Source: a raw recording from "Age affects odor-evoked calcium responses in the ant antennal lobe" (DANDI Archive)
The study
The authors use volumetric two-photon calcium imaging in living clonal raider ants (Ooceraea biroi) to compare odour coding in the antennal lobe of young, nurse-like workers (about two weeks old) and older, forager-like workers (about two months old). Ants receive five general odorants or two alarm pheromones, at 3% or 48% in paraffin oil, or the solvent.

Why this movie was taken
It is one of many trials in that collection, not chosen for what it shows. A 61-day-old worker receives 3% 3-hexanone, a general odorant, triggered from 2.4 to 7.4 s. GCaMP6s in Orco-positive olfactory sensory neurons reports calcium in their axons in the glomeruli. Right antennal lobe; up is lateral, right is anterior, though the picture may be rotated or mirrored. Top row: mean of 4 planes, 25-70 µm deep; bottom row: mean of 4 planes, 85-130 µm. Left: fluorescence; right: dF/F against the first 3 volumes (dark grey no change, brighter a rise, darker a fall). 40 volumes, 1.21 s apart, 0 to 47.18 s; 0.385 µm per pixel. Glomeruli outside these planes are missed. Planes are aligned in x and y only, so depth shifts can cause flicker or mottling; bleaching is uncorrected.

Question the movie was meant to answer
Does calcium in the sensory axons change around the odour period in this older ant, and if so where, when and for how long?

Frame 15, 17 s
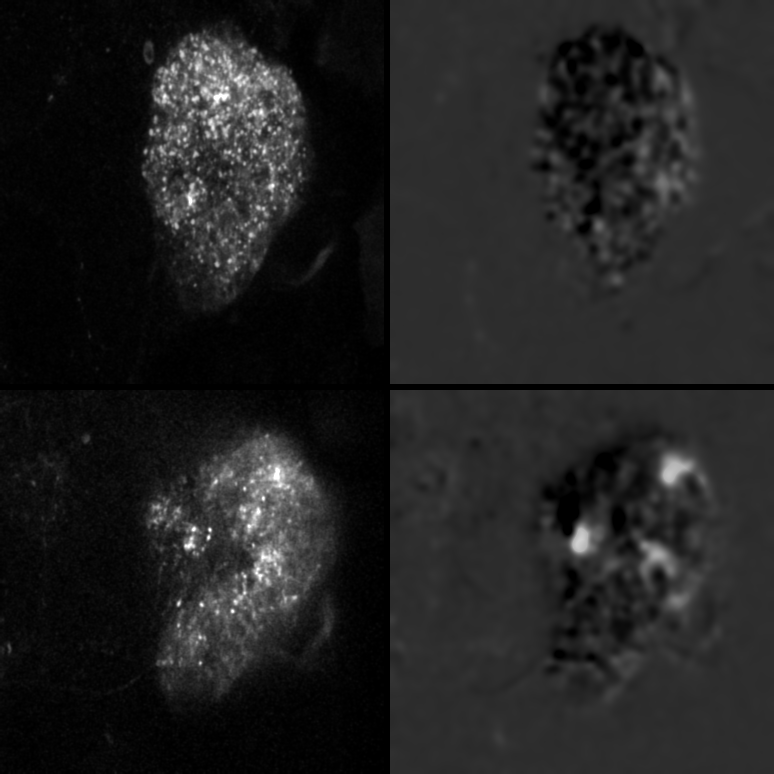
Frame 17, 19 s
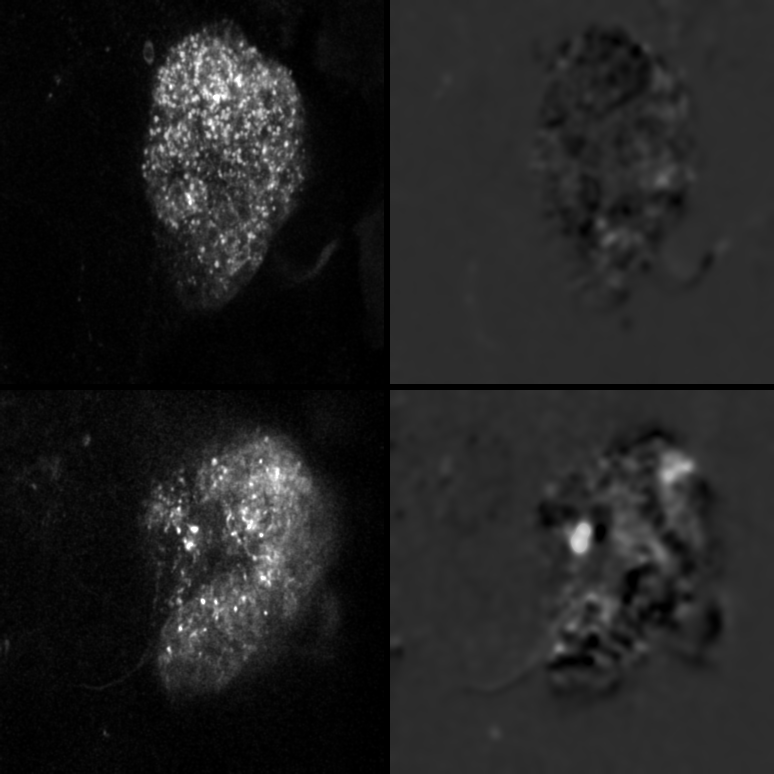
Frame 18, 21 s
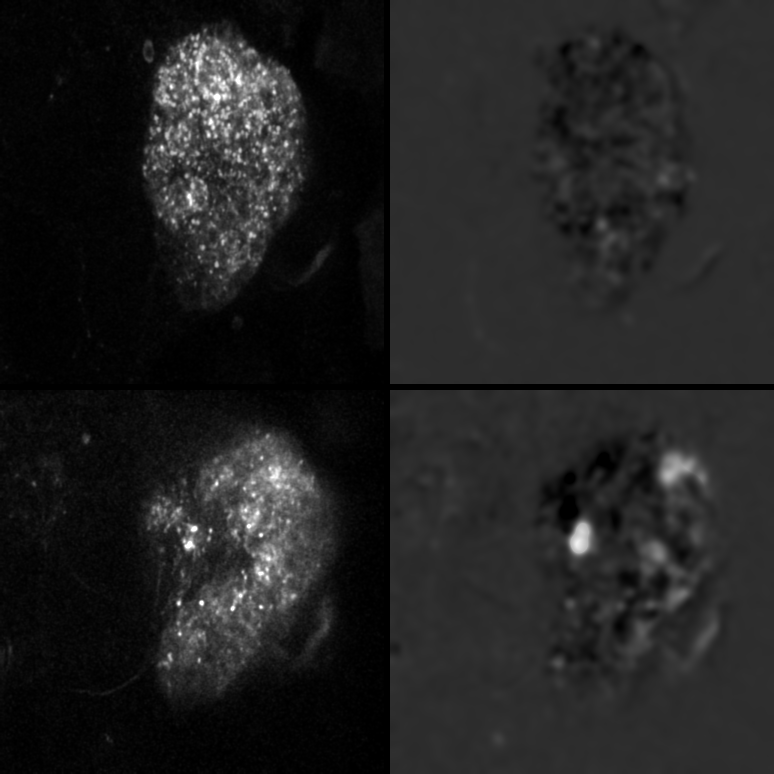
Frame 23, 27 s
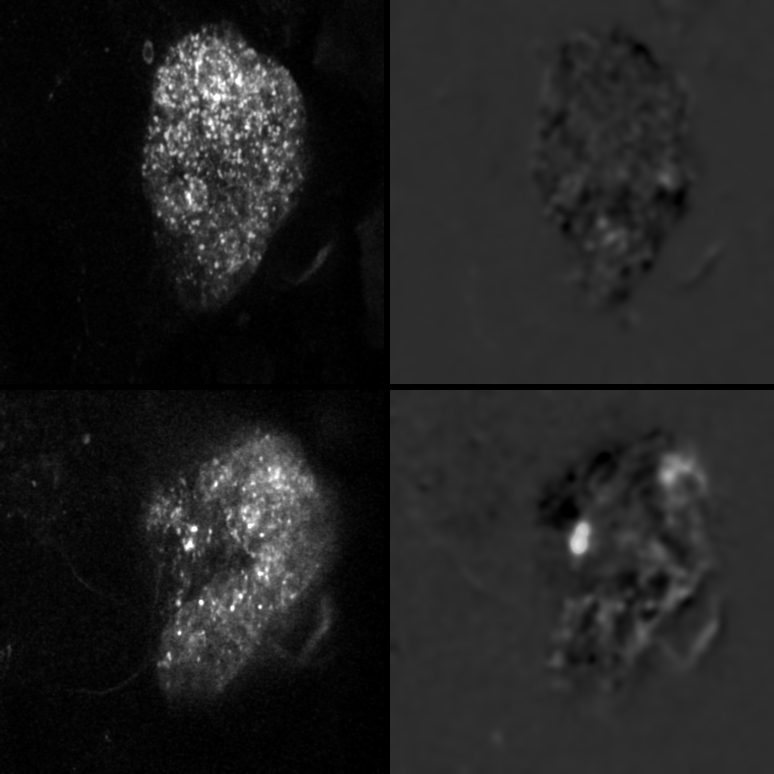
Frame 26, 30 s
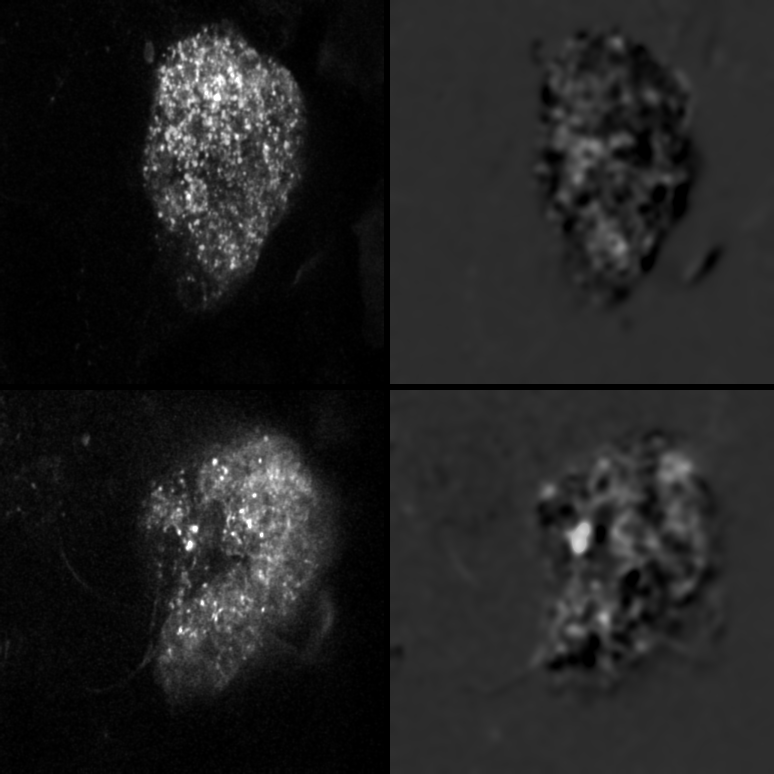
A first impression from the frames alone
Posterior terminals switch on abruptly more than 8 s after the odour and stay loaded to the end of the recording. Seen: nothing distinct at 14.5 s; a patch appears at 15.7 s, is far brighter at 16.9 s while the surrounding pattern hardly changes, peaks near 22 s at almost three times rest, and is still about 60-70% above baseline at 47 s. It stays in place through several reversible depth shifts. Established: GCaMP6s decay alone is much too fast for this, and cannot give a fresh rise. Inference: prolonged bursting, a calcium plateau or slow extrusion in a few sensory axons. The notes report a late switch-on at the same place in an ethylpyrazine trial, and already bright terminals in a 3-hexanone repeat, so recurrent odour-independent activity is likelier than a delayed 3-hexanone response. Damaged axons, or a local displacement that the rest of the lobe does not share, remain possible.

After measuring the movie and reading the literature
Ant smell terminals light up late, fade slowly
In one of four older ants, in two of its three recordings, a small spot of smell-nerve endings suddenly brightened about threefold a few seconds after the odour command ended and faded over half a minute; whether it was spontaneous or a late after-effect of the trial cannot be told.

One of four older ants shows this, in two of its three recordings. The boldest claim I keep is that narrow. What could not be tested comes first: there was no solvent trial, trial order, single-plane stack or calcium-insensitive marker, so the cause is open. The one timing test I could run leans against spontaneity: two independent random onsets would both fall between odour offset and 16 s with P=0.05, in a window chosen after the fact.

What is seen is solid. In the deep planes, a group of sensory-axon puncta rests for 14.5 s, climbs from 348 to 942 units in three volumes, and is still 1.7-1.8 times rest at the end. At least two puncta about 6 um apart rise together. With ethylpyrazine the same site rises from 10.9 s, more gradually, to 3.6 times rest. Clipped pixels do not create this: never-saturated pixels give 2.74 and 3.27 times.

Could the averaging have made it? The picture averages four planes 15 um apart, and the brain moves in depth. In the best depth-matched frame pairs the patch is 1.73 and 2.51 times brighter, while the rest of the lobe beyond 32 px never exceeds 1.16. So tissue-wide movement is excluded. A shift of these few fibres alone is unlikely but not excluded; some neighbouring pixels do lose light, though less than the patch gains.

The first reader's account of persistence should be dropped as a special feature. The ordinary 3-hexanone glomerulus fades with a time constant of 21 s here and 32 s in the repeat, against 27.5 s for the patch. The oddity is the late start.

Its account of cause is possible, not established. Different latency and rise after two unlike odours, and no clear onset in the second 3-hexanone trial, favour intermittent self-generated activity (about 40%). Both onsets following odour offset favour a loosely timed after-response of the trial (about 40%). Movement-linked activity, local displacement and damage share the remainder.

Other evidence did not help. The small rise in the 3-hexanone repeat is matched by a control site, and a late rise in another ant cannot be depth-matched. No other ant shows an onset at this site, with one movie each and one of those strongly dimming.

The source text does not describe it; figures were not seen. The nearest opened paper reports off and prolonged calcium responses in fly sensory axons (PMC5960692). New here is only a later, slower, single-site instance in one adult ant. Onset times from all this ant's trials, solvent included, would decide: scattered means spontaneous, clustered after offset means a late response.

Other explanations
1) Late or off-type response set off by the trial (airflow change, lingering vapour, disinhibition), about 40%. For: both onsets follow odour offset, by about 3.5 and 8 s; chance P=0.05; off and prolonged responses exist in fly ORN axons (PMC5960692). Against: 4.8 s jitter, unlike odorants, no clear onset in 1 of 2 3-hexanone trials.
2) Activity linked to the animal's own movement or self-released odour, about 10%. For: pattern correlation dips shortly before both onsets. Against: similar dips, e.g. about 40 s in main, are followed by nothing.
3) Local displacement of these fibres, or fibres entering a sampled plane, about 5%. For: 4 planes 15 um apart are averaged; losses around the patch are not negligible (82,000 units lost against 146,000 gained in main; 58,000 against 234,000 in ethylpyrazine). Against: gains exceed losses, the rise survives depth-matching, fades smoothly, and recurs at the same site.
4) Damaged axons loading calcium, about 5%. For: the head is opened surgically. Against: the signal falls again in both trials, and a normal odour response occurs elsewhere in the same lobe.
Bleaching, display scaling and clipping cannot make a local threefold rise that is still present in unsaturated pixels.

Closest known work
Nearest opened: PMC5960692 (passages): Drosophila ORN axons show on, off and prolonged calcium responses after 10 s odours; most positive responses return to baseline within a 20 s recording. Same: a calcium rise in sensory axons after odour offset. Left as new: a rise starting 3.5-8 s after offset, confined to one small site in one adult ant, with different latency after two odours, outlasting 30 s. 
PMC13733831 (opened; abstract only): spontaneous calcium transients in developing pupal OSNs of this species; differs in age and in not concerning odour trials. 
PMC11265976 (opened): source; slow PGb decay in old ants, no late onset described. 
PMC5988719 (not opened; abstract): basal activity in fly larval ORNs. 
PMC3226658 (not opened; abstract): calcium stores in fly ORN terminals. 
The earlier whole-lobe paper (ref. 18) could not be opened: the id I tried, from memory, was not in the collection. It may contain related data.

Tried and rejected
Depth shift shared with surrounding tissue: rejected. Duplicated frames, bleaching, clipping: rejected. Exceptional persistence: rejected. A third late onset in the 3-hexanone repeat: depth-matched rise 1.12-1.27x at the patch, but 1.08-1.23x at a control site, so not counted. A late rise elsewhere in another ant (rec_16043569, 1.5-1.6x from about 22 s): the best depth match is only r=0.56 and ratios run 1.15-1.64, so inconclusive and no longer used as support. Bright puncta beside the posterior cluster in rec_16037761 and rec_16043569: possible counterparts, identity not shown. In rec_16041325 the deep lobe dims strongly, so a late rise there could be masked. The first run of the null test stopped on a coding error and was redone.

